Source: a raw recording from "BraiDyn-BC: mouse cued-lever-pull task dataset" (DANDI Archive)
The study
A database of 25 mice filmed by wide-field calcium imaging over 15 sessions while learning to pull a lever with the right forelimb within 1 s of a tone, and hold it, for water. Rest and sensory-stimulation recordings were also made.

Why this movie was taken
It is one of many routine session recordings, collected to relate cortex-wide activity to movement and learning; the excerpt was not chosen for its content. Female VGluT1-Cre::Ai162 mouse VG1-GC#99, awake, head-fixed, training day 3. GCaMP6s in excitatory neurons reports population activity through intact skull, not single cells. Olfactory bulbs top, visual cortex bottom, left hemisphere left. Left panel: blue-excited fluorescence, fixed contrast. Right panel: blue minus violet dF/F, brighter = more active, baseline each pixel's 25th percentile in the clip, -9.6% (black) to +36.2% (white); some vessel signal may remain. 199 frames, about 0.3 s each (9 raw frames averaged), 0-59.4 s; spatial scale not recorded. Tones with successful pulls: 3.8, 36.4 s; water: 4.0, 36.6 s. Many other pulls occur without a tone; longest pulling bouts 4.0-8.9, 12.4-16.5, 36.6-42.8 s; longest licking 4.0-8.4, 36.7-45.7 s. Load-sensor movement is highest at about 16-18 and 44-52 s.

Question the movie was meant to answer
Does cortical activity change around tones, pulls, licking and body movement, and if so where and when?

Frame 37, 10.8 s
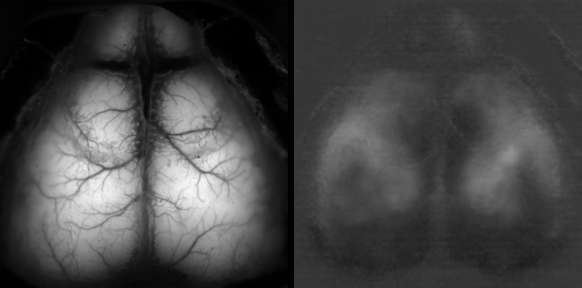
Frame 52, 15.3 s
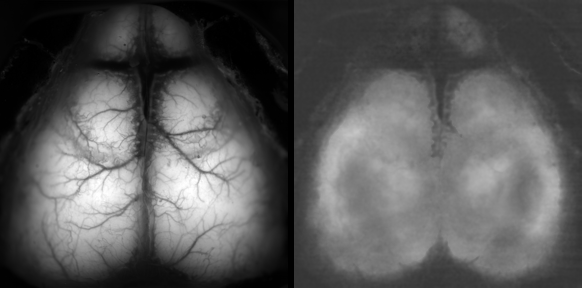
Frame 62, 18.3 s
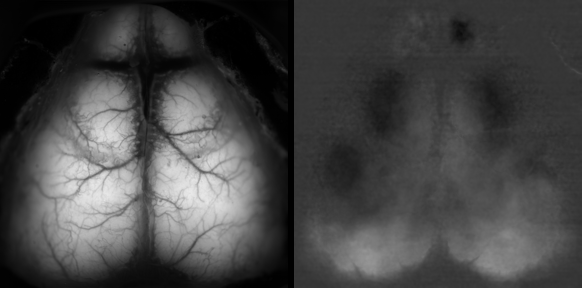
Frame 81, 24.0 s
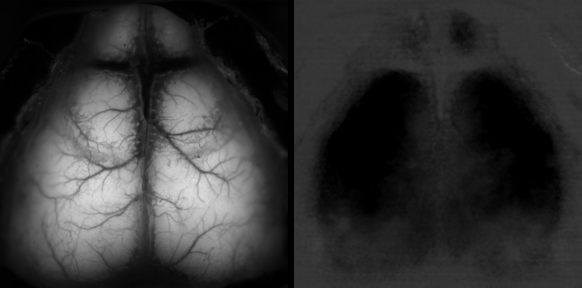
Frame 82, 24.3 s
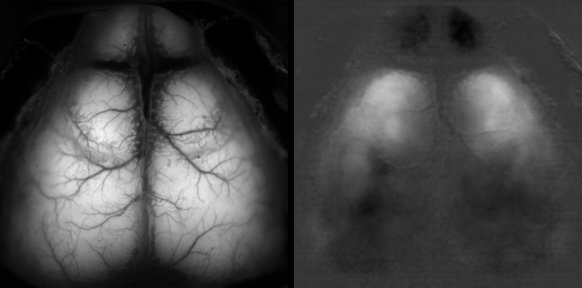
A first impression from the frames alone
Bulb dominance changes sides across the first strong-movement episode. Seen: the right bulb is above baseline while the left stays near it at 6.6, 8.4, 9.9, 10.8, 13.5 and 15.0 s. Both bulbs brighten at 16.8 s. A small right-bulb patch is then below baseline at 18.3-18.6 s, and the left bulb is the more active at 20.1, 21.9, 25.2 and 28.8 s, with the right still low at 24.0 and 27.0 s. The notes report left dominance but not the reversal. Established: sensory input to each bulb comes mainly from its own nostril. Inference: airflow or odour access may have changed between nostrils, for example after face contact, or descending drive may differ by side. A blood or pressure shift in one bulb is the main alternative.

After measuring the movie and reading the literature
The two smell centres briefly fell out of step
In 1 of 5 one-minute recordings from awake mice, the relatively more active olfactory bulb changed from right to left within about a second; the cause is unknown, and the only other recording in which the two bulbs separated this way came from the same mouse under anaesthesia.

What is missing comes first: no movie here measures breathing or nostril airflow, the raw violet channel was unavailable, and the only indirect test of a gain or airflow change did not hold up outside this clip. The cause is untested.

Each olfactory bulb gets its direct sensory input from its own nostril (established), yet in 4 of 5 awake clips the two bulbs move almost as one (r 0.97-0.99). This clip is the exception (0.88). From about 5 to 16 s the right bulb sits 3-5% above baseline while the left is nearly flat. Both then surge, and between 15.9 and 17.1 s the left-minus-right difference goes from -5 to +5%. The left stays relatively higher for the next ten seconds and more. The reversal appears in 5 of 5 sub-regions, fills each bulb and ends at the midline. It survives four baselines, and a step this large appears in 0.2% of phase-randomised copies, although the clip was chosen because the step had been seen. The reader's frames are right; a single crossover is not, since the sides also change near 51.5 and 54.5 s.

Blood is unlikely: the step is +7.5% in blue and -0.9% in implied violet, which does detect the venous sinus. In-plane motion is below 0.3 pixel. Nine-frame averaging should suppress sniff-rate aliasing, not create it (inference).

The only other clip with side separation, 1 of 5, is the same mouse anaesthetised: the relatively higher side changes about every 10-14 s, in blue but not implied violet. Its slow correlation of -0.06 means uncoupled, not proven alternating. The same mouse a day earlier shows no such separation, nor do three other mice. The positive evidence is therefore two clips of one mouse.

Airflow is a reasonable guess. Naris block in rats changes bulb rhythms in opposite directions on the two sides, and here the higher side also fluctuates more (r 0.74-0.89). But that relation has the opposite sign in the same mouse the day before (-0.38 to -0.70) and is absent under anaesthesia, so I do not rely on it. Central drive fits equally well. Movement is not shown to matter: load follows the summed bulb signal (0.91), not the difference (0.10).

The source paper treats the bulb as one area tracking the pupil, with no laterality in the passages read. The human nasal cycle takes hours. I found no report of spontaneous reversal in seconds, but two likely precedents could not be opened. The deciding test is whole-session raw blue and violet traces in all 25 mice, then two-sided airflow recording.

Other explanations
1. Blood or pressure shift in one bulb (about 12%). For: simple violet subtraction; raw violet unavailable; implied violet L-R correlates -0.54 with D. Against: the step is +7.5 in blue and -0.9 in implied violet, so subtraction adds only about a tenth of it.
2. Central side-specific drive or crossed inhibition (within the 30% above). For: separation persists in the anaesthetised clip; the gain relation expected of airflow does not generalise. Against: no direct evidence.
3. Chance crossover of slow drifts, or unequal arousal responses (about 18%). For: D has a 4.5 s 1/e time and about five crossings; 1 of 5 awake clips; the excerpt was selected for the observation; absent the previous day. Against: 0.2% of phase-randomised copies match the step.
4. Registration, illumination, focus or processing (about 5%). For: axial motion cannot be tested; baseline moves D's zero. Against: shifts under 0.3 px, flat background, reversal under all four baselines and in unsubtracted blue. Nine-frame averaging (0.3 s) should strongly suppress, not create, sniff-rate signals near the 3.33 Hz frame rate that would otherwise alias to slow drift (inference).

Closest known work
Nearest opened: PMC7973548, bilateral bulb recordings in ketamine-xylazine rats; unilateral naris block lowers 80-130 Hz power on that side and slightly raises the other. Same: opposite changes in the two bulbs. Differs: imposed block, electrophysiology. Left as new: a spontaneous seconds-scale reversal in bulb calcium signal, seen in one awake clip.
PMC5053491 (opened): human nasal cycle, dominance alternates over about 2 h awake; here seconds, and no airflow.
PMC5849312 (opened): left/right nasal mucosa gene asymmetry in people and rats; no bulb activity.
PMC3610170 (opened): awake mouse mitral/tufted imaging, global signal follows sniffs; passages read do not compare bulbs.
PMC11540595 (opened): odours delivered to either nostril with imaging of both bulbs; imposed.
PMC8422849 (opened): separate optogenetic stimulation of the bulbs; behaviour.
PMC3166066 (opened): sources of spontaneous bulb activity; not bilateral.
PMC12307678 (opened): source.
Not openable: PMC6705078 (Parthasarathy and Bhalla 2013), PMC6671652 (Kikuta 2008), PMC13035057 (Dikecligil 2023). The first two could hold a precedent.

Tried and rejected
- Gain/airflow signature: positive here, opposite in the same mouse a day earlier, absent under anaesthesia, mixed elsewhere. Withdrawn as general support; the circular-shift p of my first version was too optimistic.
- 'Trading places' under anaesthesia: slow correlation is within the null. Withdrawn in favour of loss of coupling.
- Ripple under anaesthesia as a breathing test: larger in frontal cortex than bulb (0.96 vs 0.36), so uninformative.
- Load as driver of side: r=0.10.
- Water/licking as cause of right bias: D is about 0.4 in the second reward bout, 37-43 s.
- In-plane motion, blood, baseline choice, cortical scatter: tested, do not explain the switch.
- Fixed left gain: explains D in GC52 and GC78 (R2 0.85, 0.61), not here (0.05).
- GC52 implied violet: unreliable in the dim right bulb (sd 4.75).
- Ten searches gave no spontaneous seconds-scale bulb reversal.

